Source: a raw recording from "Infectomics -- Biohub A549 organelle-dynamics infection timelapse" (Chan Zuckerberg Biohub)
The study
Live A549 human lung adenocarcinoma cells carrying fluorescent reporters are filmed by light-sheet fluorescence and label-free microscopy under three conditions: uninfected, dengue virus (MOI 5) and Zika virus (MOI 5), with 81 fields per condition, each condition in one well.

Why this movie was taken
It is one field of the uninfected control (well B2; no virus or vehicle added), for comparison with the infected wells. It was not chosen for what it shows and may be uneventful. Left panel: fluorescence, green = CAAX-mScarlet (plasma membrane), magenta = H2B-IFP (nucleus). Right panel: label-free phase of the same field, one plane. No channel reports infection. 0.260 µm per pixel; 11 frames, 120 min apart, from 5 h to 25 h after the other wells were infected (taking the archive's 'hours post perturbation' as the first frame). Fluorescence is a projection that may not span the cells' whole depth, shown with gamma 0.7 and fixed contrast; the brightest parts can saturate. Bleaching, drift and focus are not corrected. Fields of one well can overlap, so they are not independent replicates.

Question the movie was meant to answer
How do the shape, membrane, nuclei, number and arrangement of uninfected A549 cells behave over these 20 h, as a baseline for the infected wells?

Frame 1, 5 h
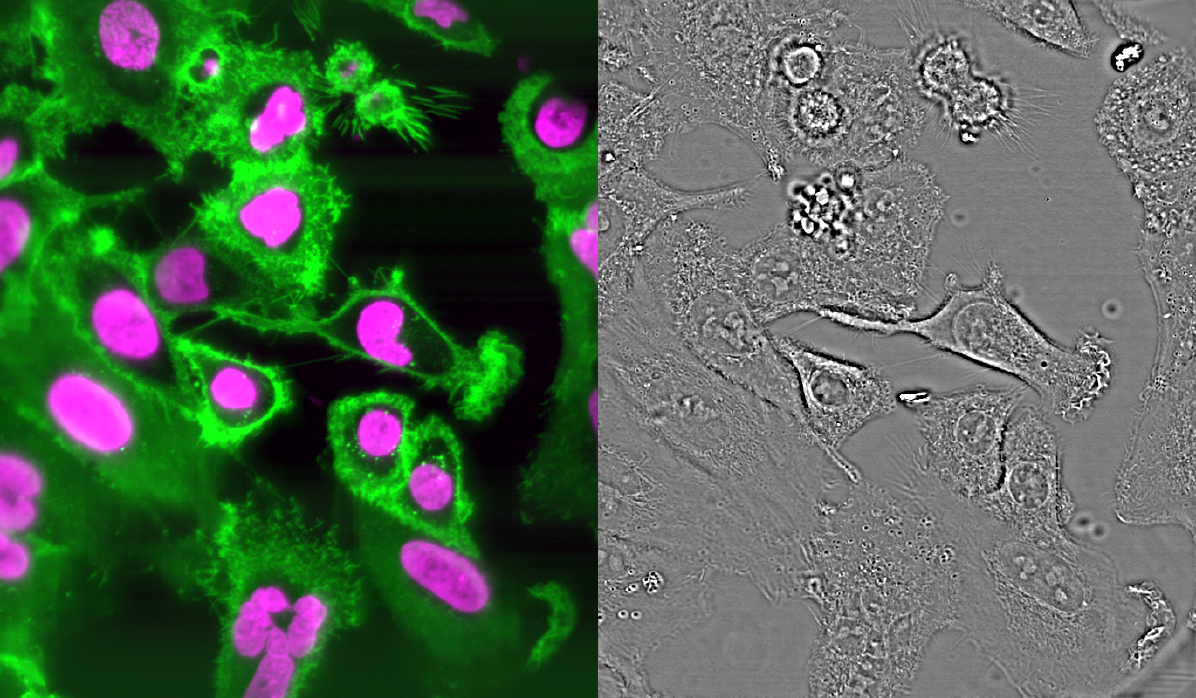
These A549 cells, an alveolar-type carcinoma line, form a loosely attached, motile epithelial sheet. CAAX-mScarlet, held in the membrane by its lipid anchor, outlines the cell surface with its ruffles and fine protrusions, while H2B-IFP marks chromatin and so reports nuclear shape and division. In such cells, actin assembly pushes the front edge forward, adhesions grip the substrate and myosin retracts the rear, while cycling cells round up to divide. With no virus here, the coming 20 h show how much migration, division and death occurs anyway.

At 5 h the culture is subconfluent, with spread, flat cells bordering open substrate. One cell is clearly polarised, with a ruffled membrane at one end and a long thin process at the other, probably its trailing tail. Two compact neighbours pressed together may be recent sisters. A rounded pair is anchored by radiating fibres, probably retraction fibres left as the cells rounded; they could be finishing division or detaching, and their faint H2B does not settle it. Most nuclei are smooth ovals, but several are lobed or indented, including one divided into several lobes around a gap, so irregular nuclei exist without infection. Round bodies and a vesicle cluster lying on the cells suggest some background death.

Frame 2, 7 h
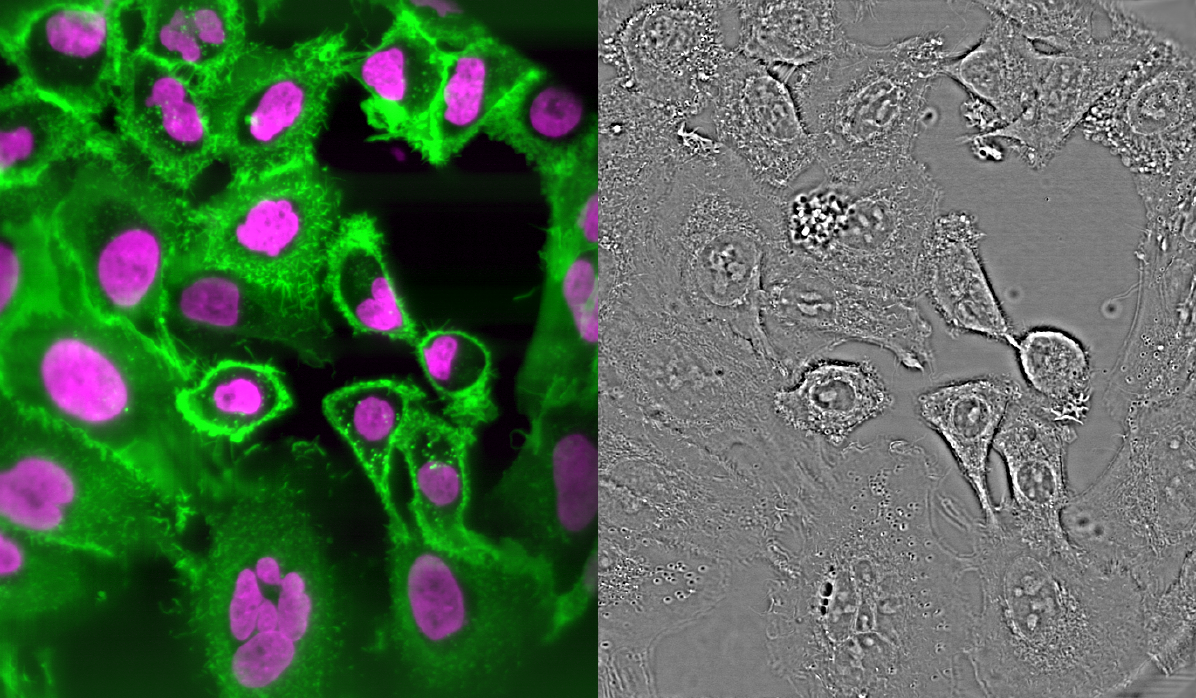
The culture is dividing and spreading into free space. The rounded pair from 5 h has probably completed division: two flat cells with clear H2B nuclei now lie side by side there, with a ruffled margin facing the gap. As adhesions re-form after mitosis, daughters flatten again. This argues against detachment.

The polarised cell probably divided too. In its place, two smaller cells joined by a thin strand extend ruffles in opposite directions. The strand may be a late cytokinetic bridge. Mitosis fits within two hours but was not captured, and an arriving neighbour or the pulling apart of a binucleate cell remains possible.

The two round bodies I took for likely death are gone, and two spread cells with lobed nuclei occupy that area, so they may have been rounded daughters. The vesicle cluster persists. The compact neighbours are separating, one drawing out a tail, and the low-H2B cell has spread into the gap. The multilobed nucleus, now wholly inside the field, keeps the separate lobes it had at 5 h, perhaps from earlier faulty chromosome segregation.

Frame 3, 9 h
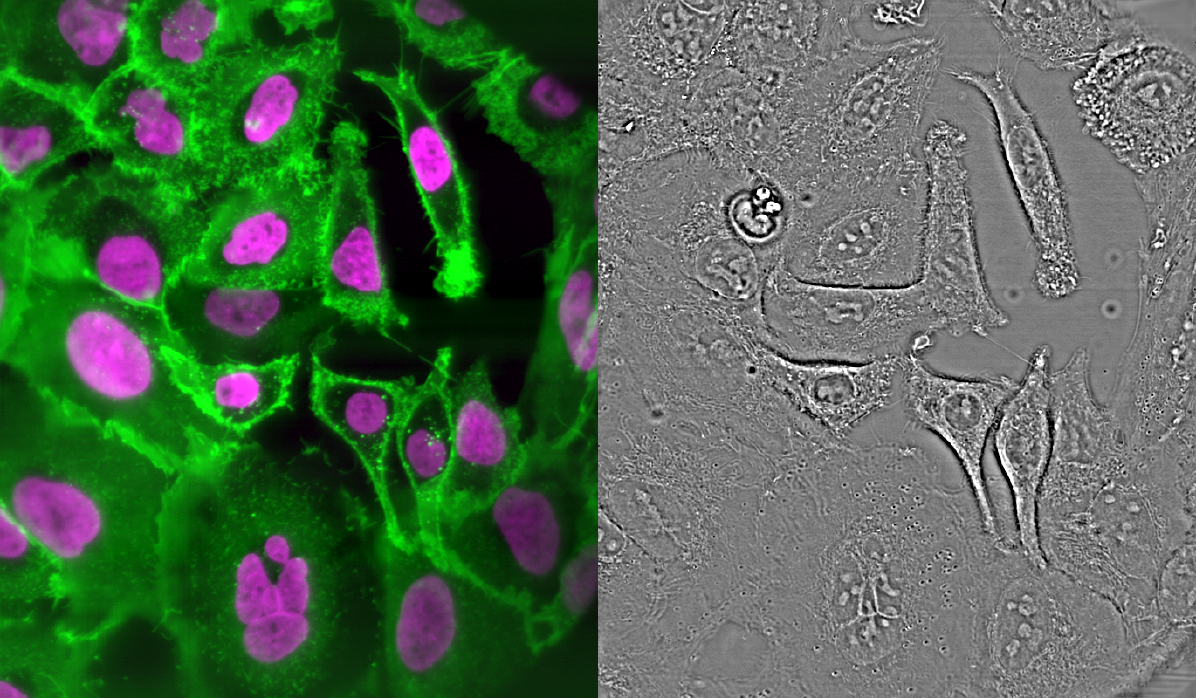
The two cells joined by a strand at 7 h have separated and are respreading, which strengthens the case that they are sisters. One has lengthened, with ruffles at both ends. The other has probably become the flat cell beside the compact pair. A fine thread still runs from the first cell's rear toward that group, probably a membrane tether or retraction fibre. The first sister's indented nucleus is now smooth, and the lobulated nucleus of a nearby cell has evened out too. Some lobing is therefore temporary, as when a nucleus re-expands after mitosis or is relieved of squeezing.

One cell of the upper pair has left its neighbour to migrate into the gap as a spindle, its dense ruffles facing open substrate and a branched tail behind. Its partner is no longer identifiable. The compact neighbours have also drawn out further.

The multilobed nucleus remains lobed but packs together more tightly. The vesicle cluster is gone from its host; a round, H2B-negative body nearby may be its remnant.

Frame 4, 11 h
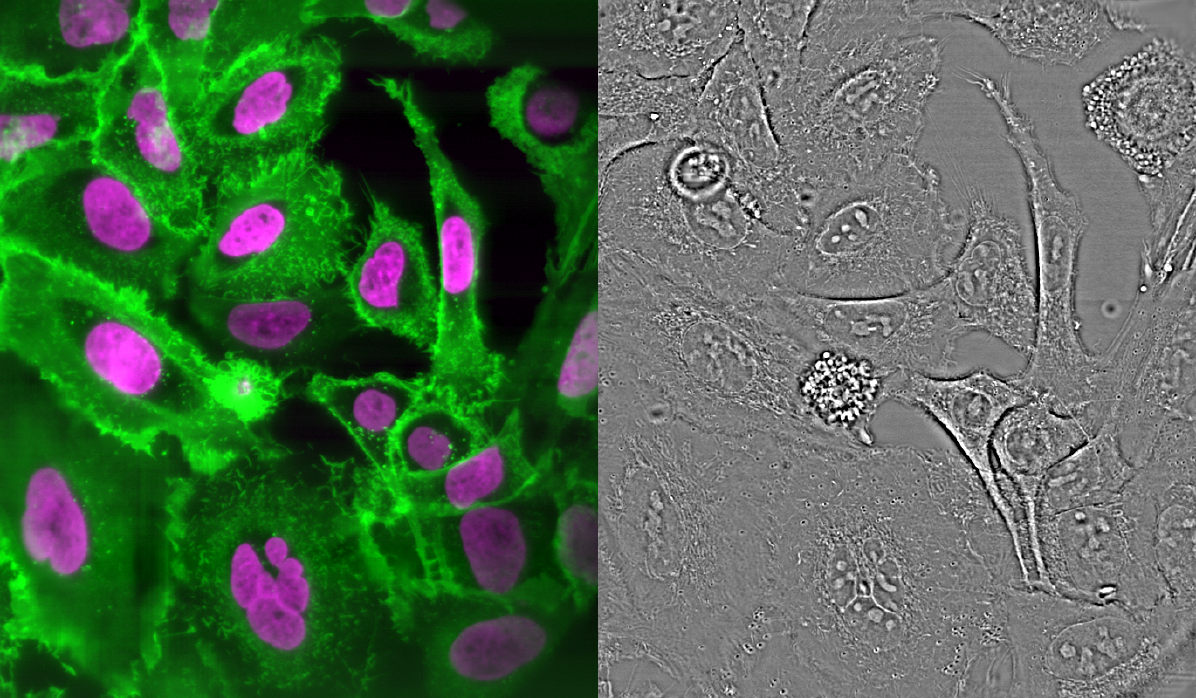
The main event is a cell death without virus. The small, angular cell left of the compact neighbours had a smooth, bright H2B nucleus at 9 h. In its place is now a contracted body covered in blebs, with only a tiny H2B remnant. This is probably apoptosis: caspases drive actomyosin contraction and blebbing while chromatin condenses. Mitotic cells can bleb, but their chromatin would not shrink to a speck. Neighbours have not yet visibly cleared the body.

The spindle cell has crossed the gap. Its nucleus advanced roughly 26 µm and narrowed, and its ruffled front has flattened against the compact group, leaving a thin tail behind. The elongated sister has pulled in its long upper end, leaving fine fibres, and its thread is gone. Its nucleus is notched again, so the smoothing at 9 h was not a settled recovery; changing cytoskeletal forces probably reshape it. One compact neighbour has rounded up but keeps an interphase nucleus. The multilobed nucleus has opened again, and its cell remains spread and viable.

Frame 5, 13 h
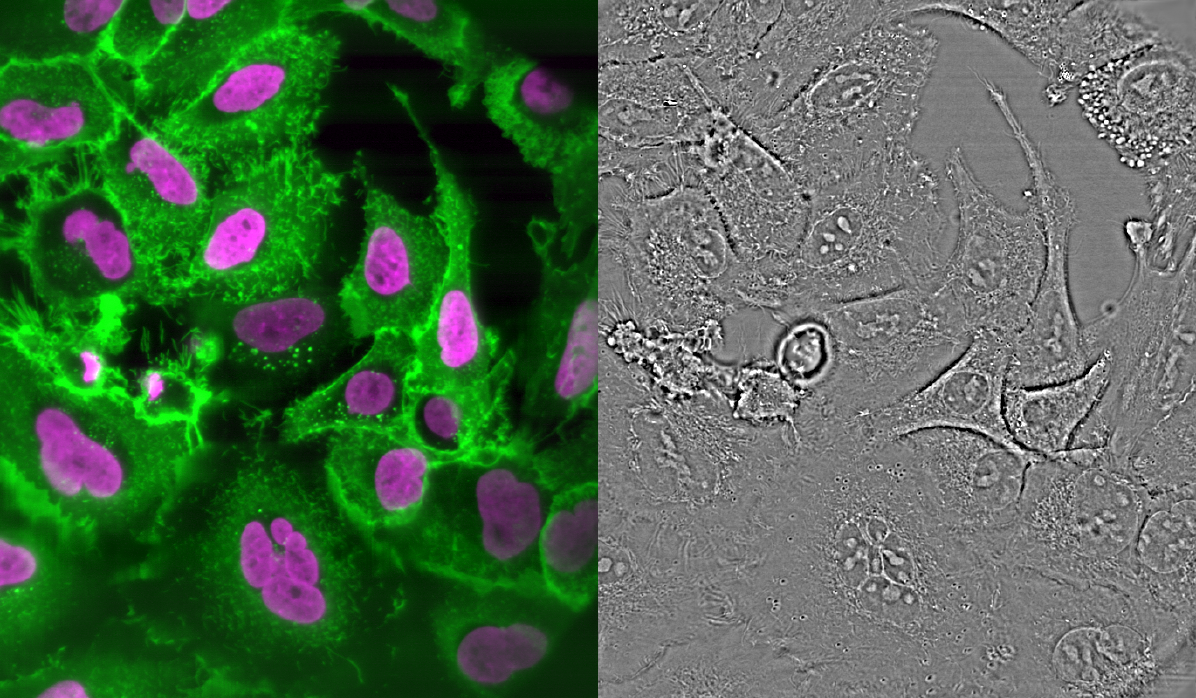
A spread neighbour of the dying cell has probably divided. Its large, bright H2B nucleus has been replaced by two small, dense, similar-sized chromatin masses about 17 µm apart, each in a compact body with a CAAX-rich border. That fits telophase, when the spindle has separated the chromosomes and the cortex pinches the daughters apart. Their rough surfaces probably reflect blebbing during cytokinesis, and the streaks across the vacated substrate are probably retraction fibres. Pyknotic death remains possible unless both masses decondense and the cells respread.

The blebbed corpse has left its old position. A smooth, refractile body with a CAAX patch and a small H2B speck, about 14 µm away beside the presumed daughters, is probably that corpse. The round body seen higher up at 9 and 11 h is a less likely source, because an irregular granular clump now lies close to where that one was.

The spindle cell's nucleus has moved another 20 µm or so toward the compact group while its tail lags. The compact neighbours have withdrawn their long tails, and the rounded one has respread. A formerly oval nucleus near the division is now probably the constricted one there, while the multilobed nucleus persists.

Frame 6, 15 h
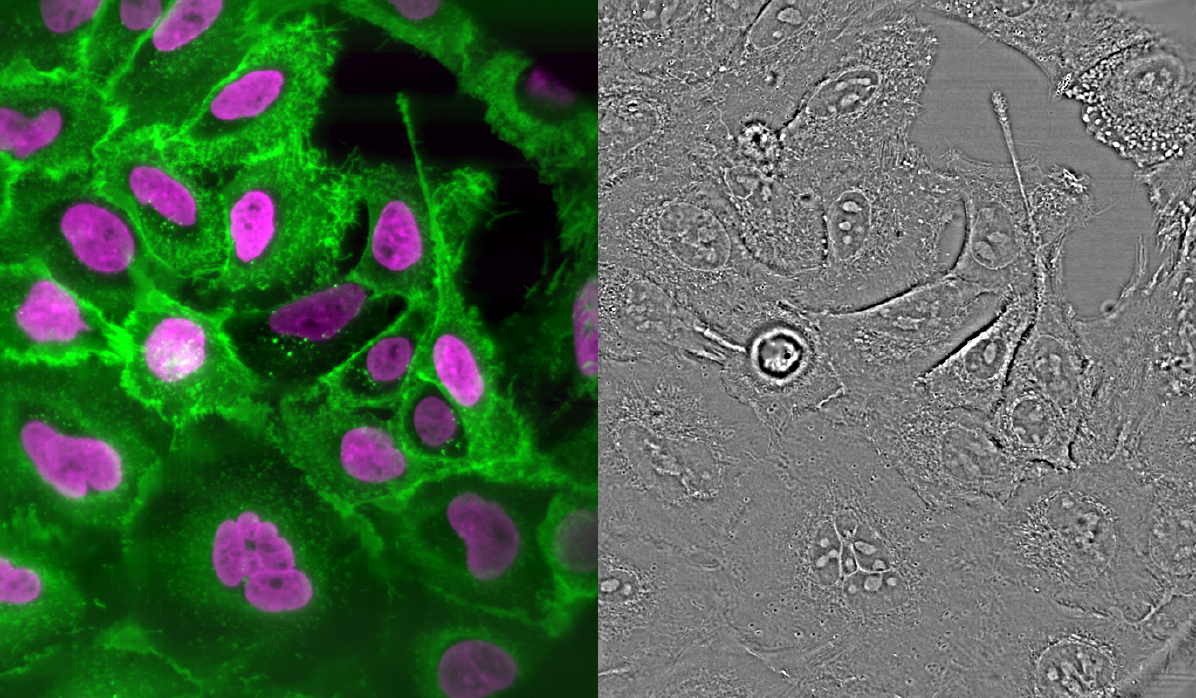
The presumed telophase is now confirmed as a completed division. The two dense chromatin masses have expanded into full-sized interphase nuclei about 34 µm apart, twice their earlier spacing, and both daughters have respread, with dense CAAX ruffles where they face each other. Pyknotic death is ruled out: chromatin decondensed and adhesion returned within two hours.

The refractile body now overlies the right daughter's nucleus, where CAAX-bright specks appear. It is probably corpse debris resting on the daughter or being engulfed by it; a projection and one phase plane cannot separate these, and the debris may add to that nucleus's apparent brightness.

The low-CAAX neighbour's nucleus has shifted about 11 µm away from the daughters and elongated, perhaps as cells pull or push on it. The spindle cell's nucleus advanced a similar distance, yet its tail tip stayed put, so the tail has thinned: rear release still lags. The constricted nucleus near the division is oval again, another reversible deformation, whereas the multilobed one persists.

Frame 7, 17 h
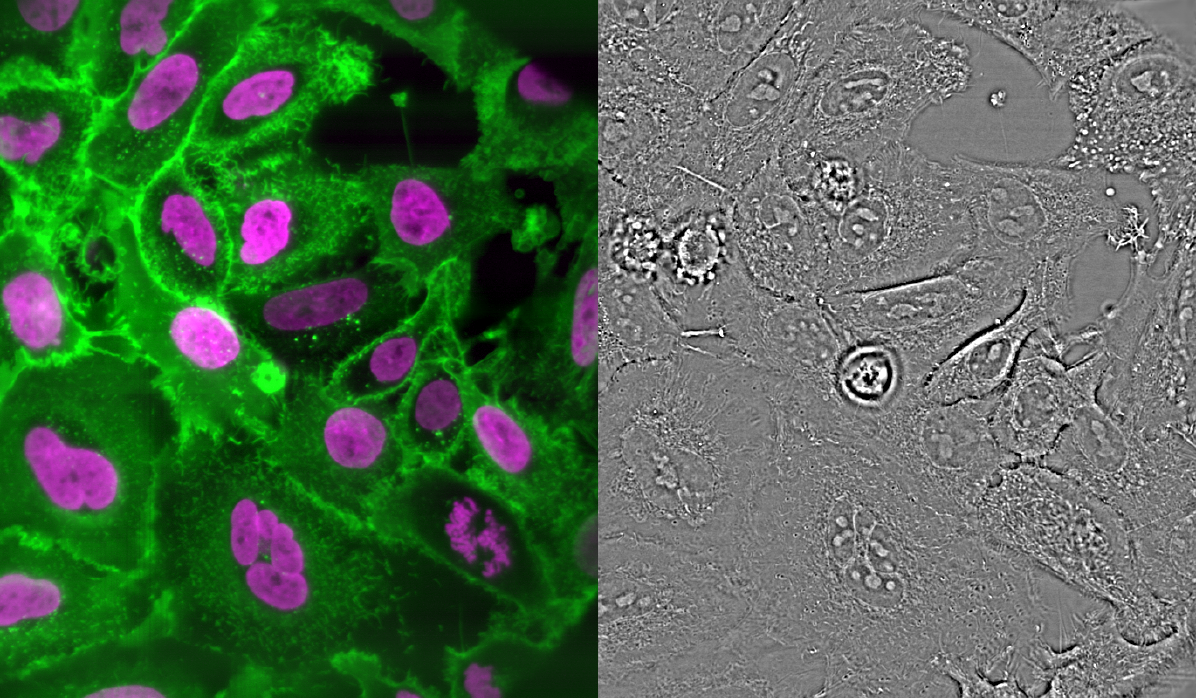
The population has entered another round of division. Below the compact group, the indented interphase nucleus has resolved into ragged, condensed H2B clumps with no smooth outline, fitting prometaphase. Its cell is still spread and elongated, so rounding lags chromatin condensation; as an irregular nucleus can still enter mitosis, its segregation is worth following.

Next to the daughters from 13 h, the large oval nucleus that was constricted at 13 h is gone, replaced by two blebbing bodies about 16 µm apart with little H2B. These are probably dividing daughters whose chromatin sits above the projection, but apoptosis fits too; respreading would decide.

The spindle cell has finally released its rear. Its nucleus advanced about 21 µm, while the old tail tip remains stuck to the substrate on a fine thread, probably torn off by contraction against persistent adhesions. The cell beside it has spread across the gap, dividing the open substrate.

The refractile body now lies beside the daughter's nucleus, favouring loosely attached debris over engulfment. That nucleus remains bright, so debris did not explain all its signal.

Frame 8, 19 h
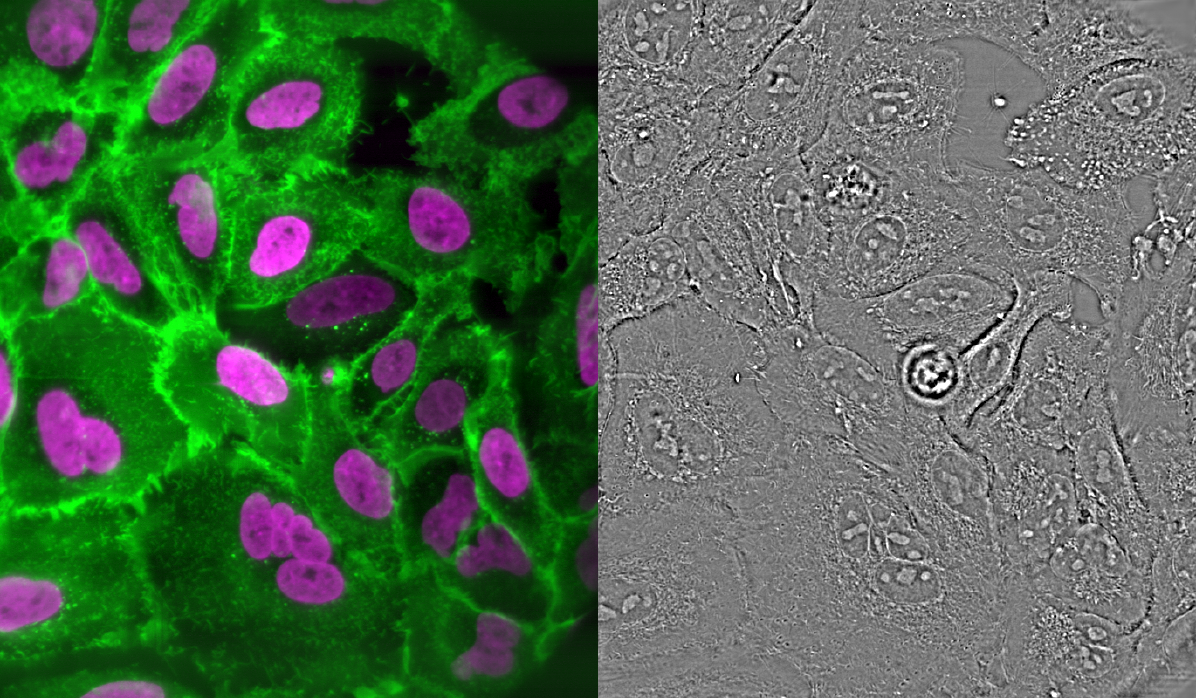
Both suspected divisions have probably ended in two-nucleus outcomes, so proliferation is outpacing visible death. Where the two blebbing bodies stood, two similar interphase nuclei now lie in spread cells separated by a CAAX-rich border. This favours daughters re-adhering after cytokinesis over apoptosis, although the large nucleus beside them has shifted or left the field, so identities are not certain. The prometaphase clumps have become two decondensed nuclei about 14 µm apart. Both are lumpy, so the indented mother nucleus did not yield smooth ones; chromosomes probably segregated roughly evenly. A curved CAAX line, about three times brighter than the cytoplasm on either side, runs between them, so cytokinesis has probably separated the daughters, although a projection cannot exclude a fold of membrane lying above.

The refractile body has travelled about 17 µm to the edge of the compact group, carrying a small H2B speck. That supports loose corpse debris, not cargo inside the daughter.

The open substrate has narrowed as ruffled cells advance from both sides. The spindle cell's stranded tail tip has lost its thread and shrunk to a small remnant. The multilobed nucleus has rearranged its lobes without fragmenting.

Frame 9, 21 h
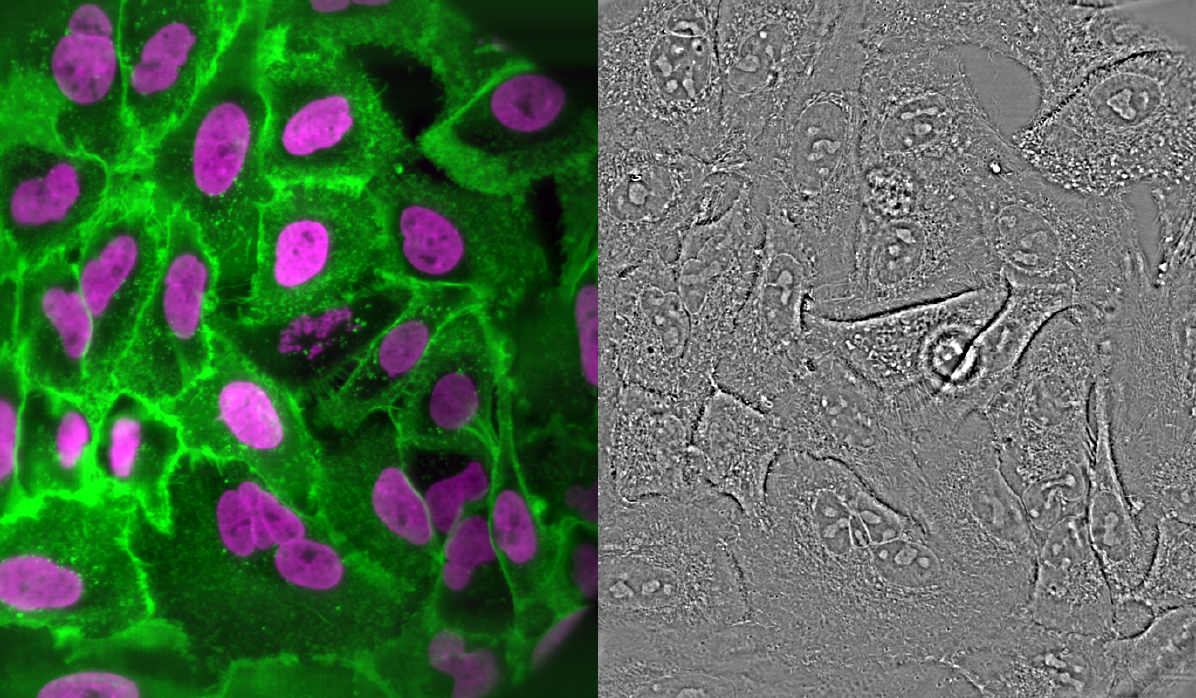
Two more cells have entered or completed mitosis, so proliferation continues as the sheet closes. On the left, the large spread cell with the deeply notched nucleus has probably divided: two dense, similar-sized H2B masses, about 14 µm apart, now lie in separate compact cells with a CAAX-rich border between them. That fits late telophase or early G1, before chromatin fully re-expands. A notched nucleus therefore does not prevent roughly even segregation. Their neighbours have shifted toward the area the mother vacated, probably spreading as it rounded.

The low-CAAX cell beside the compact group is now entering mitosis. Its smooth, elongated nucleus has become separate H2B threads and clumps, fitting late prophase or prometaphase. Its sharpened phase edge and fine fibres suggest rounding has begun, but it is still elongated, so condensation again precedes full rounding.

The earlier pair of lumpy nuclei remains irregular. The CAAX line between them persists as they crowd together, supporting completed cytokinesis, and the multilobed nucleus persists. The refractile corpse debris now lies against the prometaphase cell, and no new death is evident.

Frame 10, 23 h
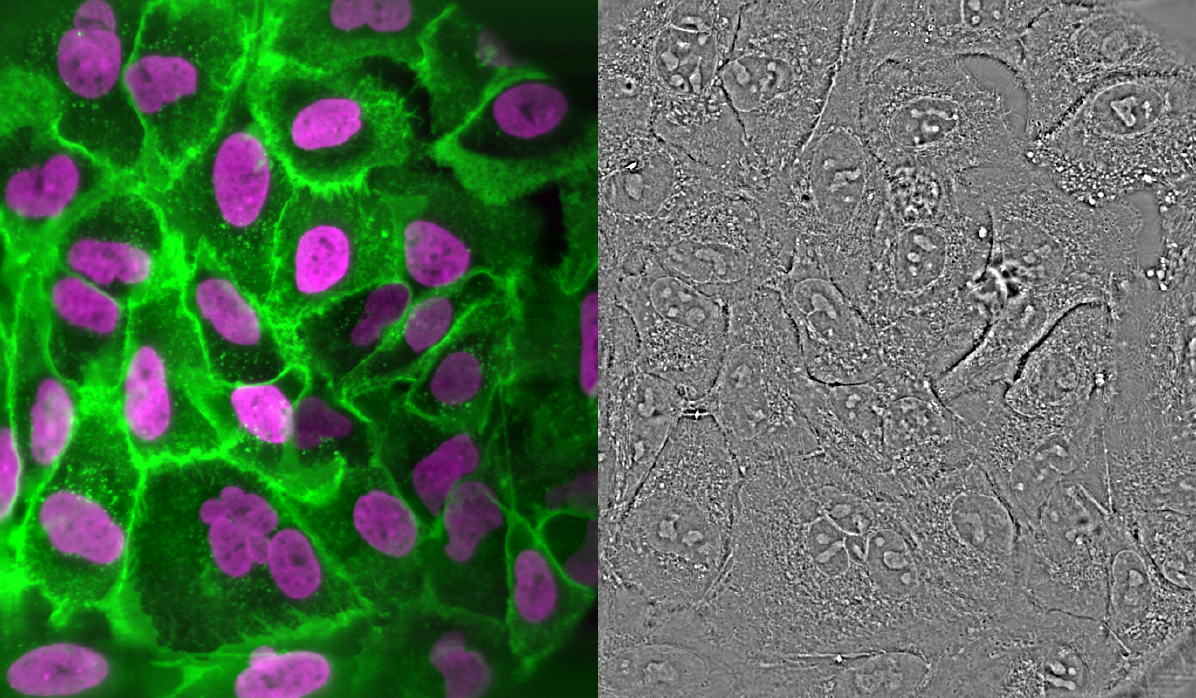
Both divisions from 21 h have probably finished, and the daughters are rejoining the sheet. The prometaphase cell's condensed H2B has been replaced by two dim, decondensed nuclei about 34 µm apart, in low-CAAX cells like the mother. The shared low reporter levels support sister identity, although the division itself fell between frames. One daughter lies against the strongly H2B-positive neighbour, whose nucleus has become smaller in outline and angular, perhaps squeezed by the newcomer.

On the left, the two dense nuclei have enlarged and moved from about 14 to 26 µm apart as their cells respread, supporting early G1. A short phase-dense strand between them, with a bright bead at its middle, may be a lingering cytokinetic bridge with its midbody.

The round refractile corpse is gone; an irregular clump about 23 µm away is probably its collapsed remains, displaced as the mitotic cell rounded or its daughters spread. The multilobed nucleus opens again, its cell still spread. Ruffled cells continue closing the upper gap.

